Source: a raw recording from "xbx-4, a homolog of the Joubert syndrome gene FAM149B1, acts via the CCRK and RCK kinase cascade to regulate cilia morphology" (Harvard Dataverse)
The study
The authors film GFP-tagged XBX-4, the worm homolog of the Joubert syndrome protein FAM149B1, in sensory cilia of live wild-type and dyf-18 mutant worms. DYF-18 is the worm CCRK kinase. Movies were collected to make kymographs and measure particle velocities.

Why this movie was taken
It is one of many recordings, here of the phasmid cilia in the tail of a dyf-18 mutant. All deposited recordings are included, used or discarded, so particle movement should not be assumed. Grey is GFP::XBX-4 from the xbx-4 promoter (promoter and tag order inferred from the file name); dendrites and tissue autofluorescence may also appear. One channel (488 nm), single focal plane, full field of 512 x 512 px at 0.133 µm per pixel; 70 frames, 0.301 s apart, 0 to 20.8 s. No stimulus is recorded; age, immobilisation method and body orientation are unknown. Light smoothing, fixed contrast with gamma 0.5 (brightest spots may clip), no bleach correction. The stack was probably motion-aligned before deposit: shifting black borders and whole-image jumps or rotations can be artefacts.

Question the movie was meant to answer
Where is GFP::XBX-4 in phasmid cilia without normal DYF-18, and does any of it move along them during the recording?

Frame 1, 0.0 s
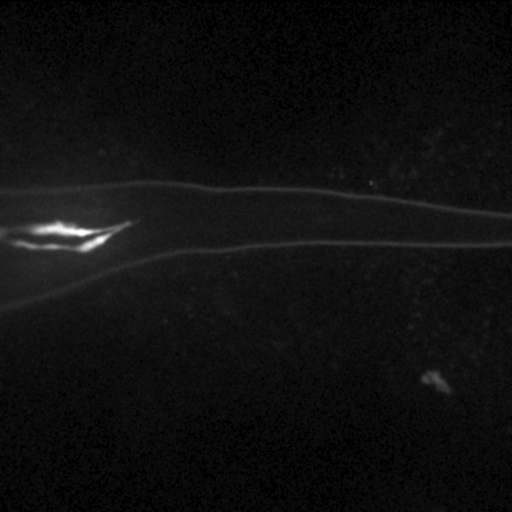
The phasmids are chemosensory organs on either side of the worm's tail. In each, the PHA and PHB neurons send dendrites rearward, and each dendrite ends in a cilium lying in a glia-lined channel that opens through the cuticle. Cilia cannot make protein, so intraflagellar transport (IFT) supplies them: kinesin-2 motors carry trains toward the tip and dynein returns them, at roughly 0.5 to 1.2 µm/s in wild-type worms. In other work, DYF-18 acts with the MAK-type kinase DYF-5 to restrain cilium length and tune IFT. This movie asks where XBX-4 sits without normal DYF-18, and whether it travels like IFT cargo.

Here GFP::XBX-4 is concentrated in two strands that converge toward the tapering tail, probably the PHA and PHB endings of one phasmid. The protein therefore still reaches the ciliary region, but unevenly: one strand has a long swollen stretch, the other a bright patch near a bend, and both thin toward a faint shared tip. This could reflect accumulation, bulged cilia or overlap in depth, and without a base marker I cannot place the dendrite-cilium boundary. The faint lines flanking the tail are probably cuticle autofluorescence. One frame cannot show transport, and near-saturated signal may hide moving particles.

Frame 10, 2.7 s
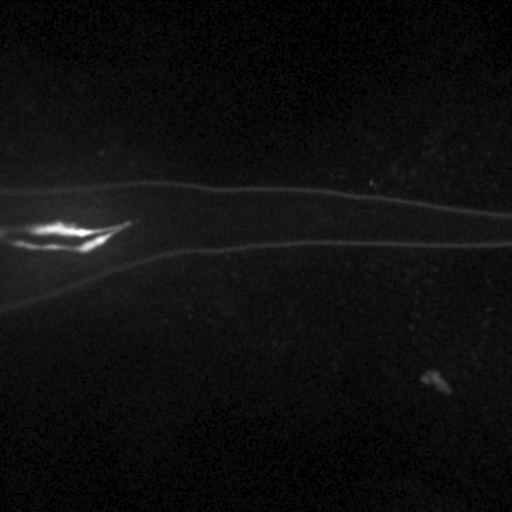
Over these 2.7 s the bulk of GFP::XBX-4 stays in place: the swollen stretch, the bright patch at the bend and the thin shared tip keep their positions and outlines, and I cannot follow any particle along either strand. An IFT train at wild-type speed would have covered roughly 1.4 to 3.2 µm, so these large accumulations are not moving as trains. They probably hold a retained or slowly exchanging pool, but steady brightness cannot separate trapped protein from balanced arrival and departure, and faint trains could pass unseen within such strong signal.

The visible strands span about 17 µm and run out of the field at their proximal end, whereas wild-type phasmid cilia are about 8 µm long (PMC11043347). Part of the signal therefore probably lies in the distal dendrites, although loss of DYF-18 can also lengthen cilia (PMC9391949). The bend is about 7 µm from the tip, making a ciliary base near it possible, but this remains a guess without a base marker.

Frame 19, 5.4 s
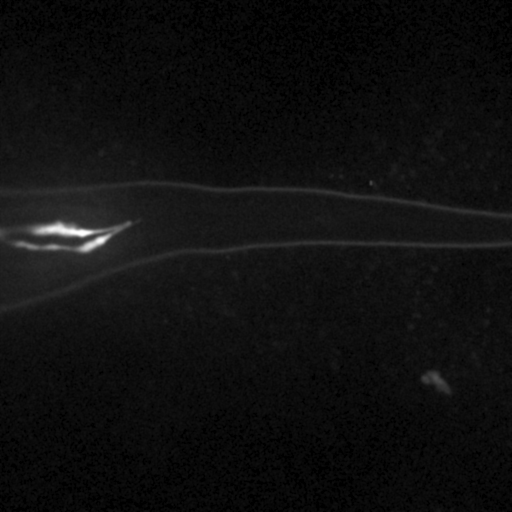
GFP::XBX-4 keeps the same distribution for a second interval. The swollen stretch, the patch at the bend and the tapering shared tip hold their positions and relative brightness, and I can follow no particle in either direction. By 5.4 s, a train at wild-type IFT speed could have covered about 2.7 to 6.5 µm, much of the way from the bend to the tip, so the accumulations look increasingly like a standing pool, probably tethered or exchanging slowly.

The thin tip is the most informative place to look, because a train there would face less standing signal. It looks marginally brighter at the end of the interval, but the difference is too slight to count as an arrival, and no spot leads up to it. This weakens the case for bright, frequent trains but does not exclude faint or rare ones. The tip also neither extends nor retracts visibly, as expected if cilium length changes over much longer times.

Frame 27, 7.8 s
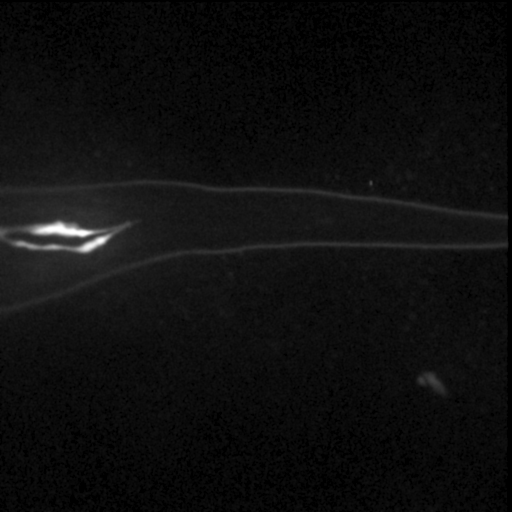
The worm's tail begins to slide rearward at about 7.2 s, after 7 s of near stillness, and by 7.8 s the phasmid neurons have moved some 0.4 µm relative to material outside the body. GFP::XBX-4 goes with them as a standing pool: the swollen stretch and the patch at the bend keep their outlines, and no particle can be followed along either strand. By 7.8 s, a train at wild-type IFT speed could have travelled about 4 to 9 µm, enough at the faster end to pass from the bend to the tip. Slow exchange or tethering therefore still fits better than bulk movement, though faint trains could be hidden.

The endings also change level as the slide starts. Within the same 0.6 s the distal tip dims by roughly a third, while the place where the strands draw together away from the tail tip brightens by more than half, and the swollen stretch and bend patch brighten by about a quarter. Material outside the worm softens at the same moment, so the moving tail probably shifted in depth; XBX-4 crossing from tip to dendrite could not brighten every proximal part so fast, and no spot leaves the tip. The converging strands would suit neighbouring PHA and PHB dendrites.

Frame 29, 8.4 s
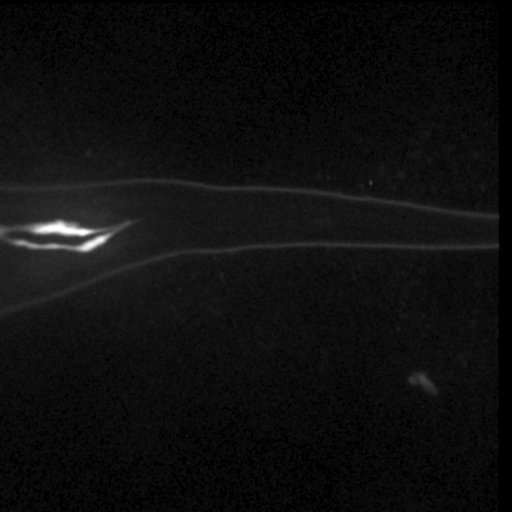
The worm's tail probably slid about 1.2 µm rearward in 0.6 s, carrying its phasmid neurons with it, while GFP::XBX-4 kept its place inside them. Material outside the body shifts steadily headward relative to the aligned cilia, whereas the cuticle outline largely stays with them, so the shift is unlikely to come from alignment alone. At about 2 µm/s, this resembles a small muscle-driven movement or passive slippage of an imperfectly held animal; the frames do not separate these. It is faster than wild-type IFT, so imperfect motion correction could mimic or blur particle tracks.

Within the neurons, the swollen stretch, the patch at the bend and both strands keep their outlines, and no particle can be followed. The tip stays about as dim as at 7.8 s, and the faint signal that has lain just beyond it since the start neither lengthens nor brightens clearly. The cilium therefore shows no growth and no cargo arrival; the endings simply remain at the level they reached when the slide began.

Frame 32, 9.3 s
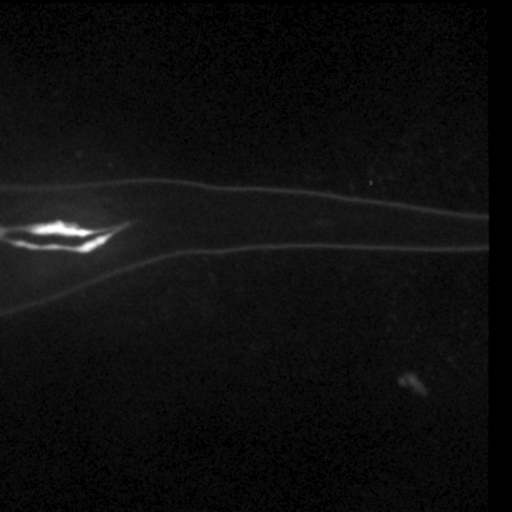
The phasmid neurons keep sliding rearward relative to material outside the worm, by another 1.4 µm or so in 0.9 s, and GFP::XBX-4 again travels with them rather than along them. At about 1.5 µm/s the movement is somewhat slower than before. The tail moves nearly as one piece: the cuticle outline beside and just behind the cilia keeps its place relative to them to within a few tenths of a micrometre, while specks lying against its outer face slip headward with the surroundings. The neurons and the body wall are therefore carried together, as expected when a whole animal creeps or slips, and nothing here calls for local shortening of the tail, although smooth outlines hide some lengthwise movement.

The swollen stretch and bend patch remain in place, and I can follow no particle. The tip and the link to it dim a little more while the proximal convergence stays bright, with no spot departing, so a further small change of level explains the tip better than ciliary retraction.

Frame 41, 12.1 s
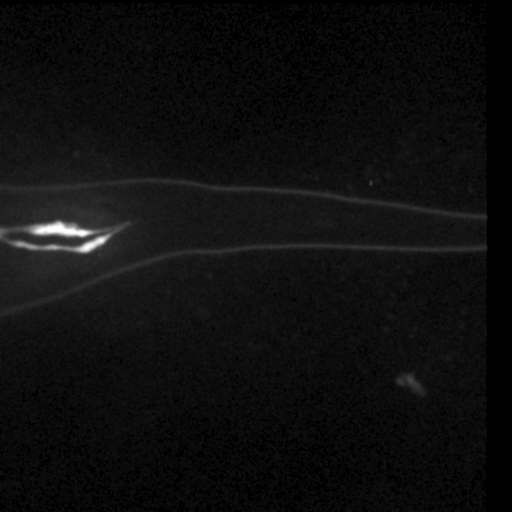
The tail's rearward slide comes to an end. Relative to material outside the worm, the phasmid neurons move a last 0.25 µm or so up to about 10.2 s, then stay still to within a few hundredths of a micrometre. Having gone about 3.2 µm since 7.2 s, they do not spring back, and the cuticle outline just behind the cilia keeps its place beside them. A single slip to a new resting position, or a brief movement that ended without recoil, would both fit.

With the body quiet, this is a better test for transport, since a wild-type IFT train would cover about 1.4 to 3.4 µm over the interval. GFP::XBX-4 still keeps its swollen stretch, bend patch and tapering tip, and I can follow no particle. The pool therefore stayed in place through the slide and its end, as expected if XBX-4 is retained or exchanges slowly. Faint trains within the bright strands remain possible.

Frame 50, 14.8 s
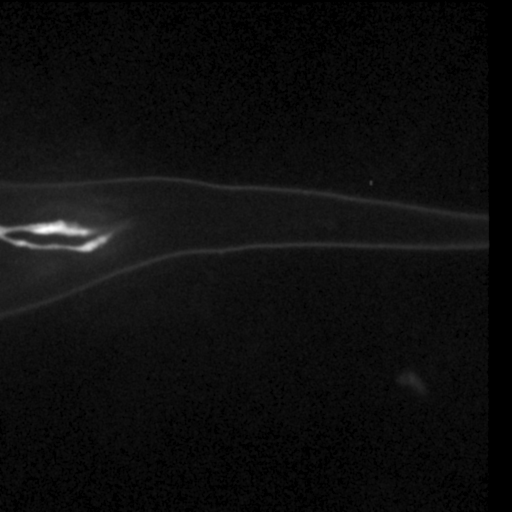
The phasmid neurons hold GFP::XBX-4 in the same two strands, but the focal plane probably shifts across them between about 12.9 and 13.5 s. The ciliary tip and the thin link from the swollen stretch to it fade by more than a third and blur, while the proximal convergence becomes over twice as bright. Material outside the worm blurs over the same time, which argues against protein draining from the tip toward the dendrites. The endings therefore probably run obliquely in depth, with tip and proximal region at different levels. The pairing of a dimmer tip with brighter proximal ends at 7.2 to 7.8 s was a smaller step in the same direction.

The rearward slide has stopped; as the focus changes, the neurons shift back headward by only about 0.2 µm. The swollen stretch and bend patch persist, though softened, and no particle can be followed in either direction. This continues to favour a retained or slowly exchanging XBX-4 pool, but the defocused tip now gives a weaker test for faint trains and cannot show whether the cilium changed length.

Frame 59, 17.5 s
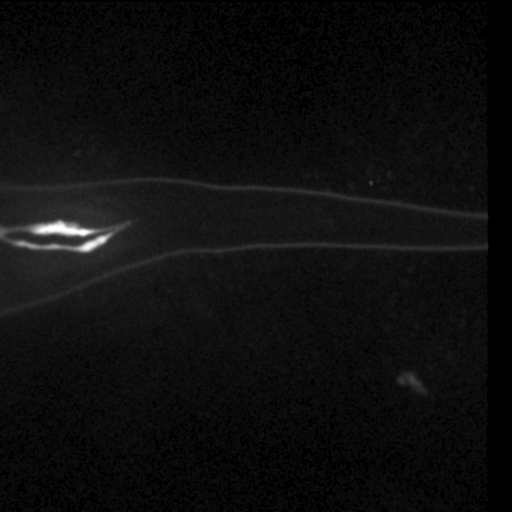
The phasmid endings come back into focus, and their distal GFP::XBX-4 reappears where it was before. Between about 15.7 and 17.2 s the tip and the thin link from the swollen stretch sharpen together, while the proximal convergence dims and material outside the worm also sharpens. Protein refilling the cilium would not sharpen outside material, so this reversal strengthens the 14.8 s reading: the endings slope in depth, and XBX-4 had not drained from the tip. The tip again lies about 7 µm beyond the bend and is as bright as before the blur, so the blur hid no measurable ciliary growth or shortening.

The tail stays almost still relative to outside material, but with focus still settling until the end this interval is only a modest test of transport. A wild-type IFT train would cover about 0.5 to 1.2 µm in its last second, and I can follow no particle along the link or tip, while the swollen stretch and bend patch stay put. A retained or slowly exchanging pool still fits best; faint or rare trains remain possible.

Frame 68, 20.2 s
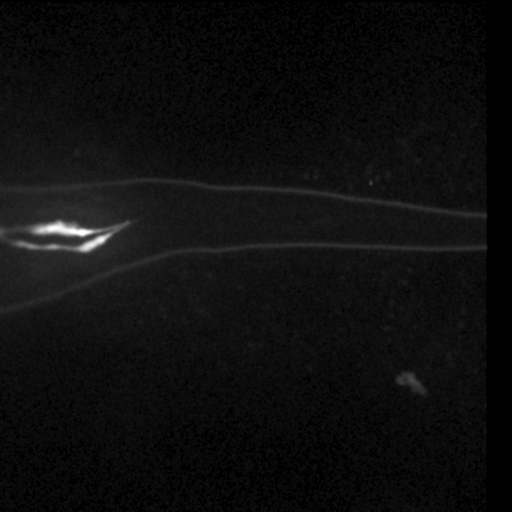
The phasmid endings keep GFP::XBX-4 in the same standing pool. The swollen stretch and bend patch stay fixed while the focal plane probably drifts a little further in the direction it took at 15.7 to 17.2 s, back toward the level of the first 7 s. The distal tip and its link brighten by about a third, the proximal convergence dims by nearly half, and material outside the worm also sharpens. The faint signal just beyond the tip, weak at 17.5 s, is clearer again. That pairing fits sloping endings better than ciliary growth or cargo delivery, and no spot leads into the tip. The 7 µm from bend to tip is therefore a minimum.

The cuticle outline behind the cilia shifts headward by perhaps 0.3 µm, although the neurons barely move relative to outside material. Focusing on a different level of the body wall could do this, so I do not read it as movement of the tail.

A wild-type IFT train would have covered about 1.4 to 3.2 µm, yet I can follow none. Near the recording's end, retention or slow exchange still fits best; faint or rare trains remain possible.

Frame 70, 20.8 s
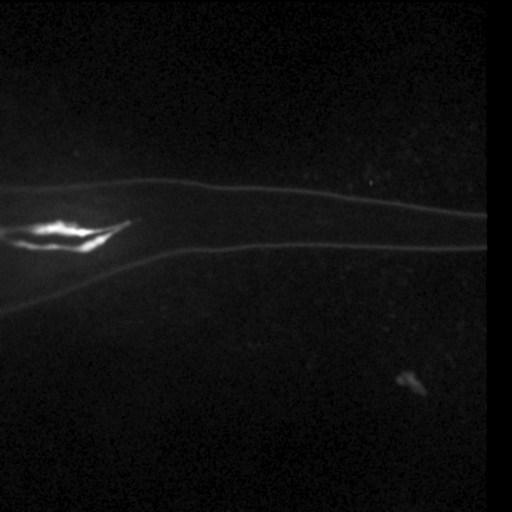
The phasmid endings do not visibly change in this last 0.6 s. GFP::XBX-4 stays in the swollen stretch, the patch at the bend and the thin tip. The faint signal just beyond the tip persists without lengthening. A wild-type IFT train would move only about 0.3 to 0.7 µm in this time, so this interval alone is a weak test.

Over the full 20.8 s, a train could have travelled the 7 µm or so from bend to tip at least once, yet I could follow none. The strongest test was the first 7 s, when body and focus were steady: repeated trains carrying about a tenth of the local signal would have stood out. In this dyf-18 mutant, XBX-4 still reaches the endings, probably including the cilia, and most of it forms a standing pool that is retained or exchanges slowly. Fainter or rarer trains could have been hidden by the bright signal, body movement and focus drift. Without matched wild-type recordings, this movie cannot show whether losing DYF-18 causes the uneven accumulation or the lack of visible transport. Photobleaching a stretch would separate trapped from exchanging protein.

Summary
The PHA and PHB neurons sense chemicals through cilia in the tail, and IFT must supply these cilia because they cannot make protein. In this dyf-18 mutant, GFP::XBX-4 fills two paired endings, probably one PHA and one PHB, from 0.0 s. One has a swollen stretch, the other a bright patch at a bend, and both taper into a thin shared tip. This pattern lasts to 20.8 s with no particle I could follow, so most XBX-4 is probably retained or exchanges slowly.

The tail slid rearward about 3.2 µm between 7.2 and 10.2 s, fastest at about 2 µm/s near 8 s, then stayed still; neurons and nearby cuticle moved together and the XBX-4 pattern stayed intact. The tip dimmed while the proximal convergence brightened in two steps, a smaller one at 7.2 to 7.8 s as the slide began and a larger one at 12.9 to 13.5 s; this reversed from 15.7 to 17.2 s and beyond. Material outside the worm blurred and sharpened in step, so sloping endings and changing focus explain this better than XBX-4 moving between dendrite and cilium.

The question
The movie answers partly. XBX-4 reaches the phasmid endings without normal DYF-18 and is unevenly enriched there throughout. It is probably inside the cilia, because signal runs to the thin distal tip, but no marker separates cilium from dendrite. I saw no movement along the endings: the main accumulations keep their places from start to end, and the slide moved whole neurons. In the steady first 7 s, repeated trains carrying about a tenth of the local signal would have been noticed. Fainter traffic is not excluded, and is a real possibility: in a longer recording of another dyf-18 worm, and more weakly in one of the wild type, brightness fluctuations averaged over almost 90 s travel both ways at about 1.1 to 1.4 µm/s, yet short stretches of those recordings seldom show it. The absence of visible trains here therefore cannot be assigned to losing DYF-18.

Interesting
1. The paired endings differ: one carries a swollen stretch roughly 8 µm long, the other its brightest patch at the bend. Another dyf-18 worm in the dataset shows a similar pair, so this is not unique to one animal. PHA and PHB may retain XBX-4 differently, or one ending may be misshapen. The difference is clear, the cause is not. Cell-specific promoters, a membrane marker and electron microscopy would test this.

2. XBX-4 spans at least 17 µm, about twice the wild-type cilium length of some 8 µm (PMC11043347), and both strands run out of the field. Distal dendrites may hold XBX-4, or the cilia may be elongated, as loss of DYF-18 can cause (PMC9391949). I favour dendritic signal, because in other dyf-18 worms the strands continue well forward, and a wild-type recording also shows signal over about 20 µm. A transition-zone marker such as MKS-5, in mutant and wild type, would decide.

3. Faint XBX-4 continues 1 to 1.5 µm beyond the brighter shared tip whenever the tip is in focus, weakens by 17.5 s and is clearer again at 20.8 s. One cilium may outreach its partner, or its distal end may hold less XBX-4. Confidence is low because focus changes. Z-stacks with a ciliary tubulin marker would test it.

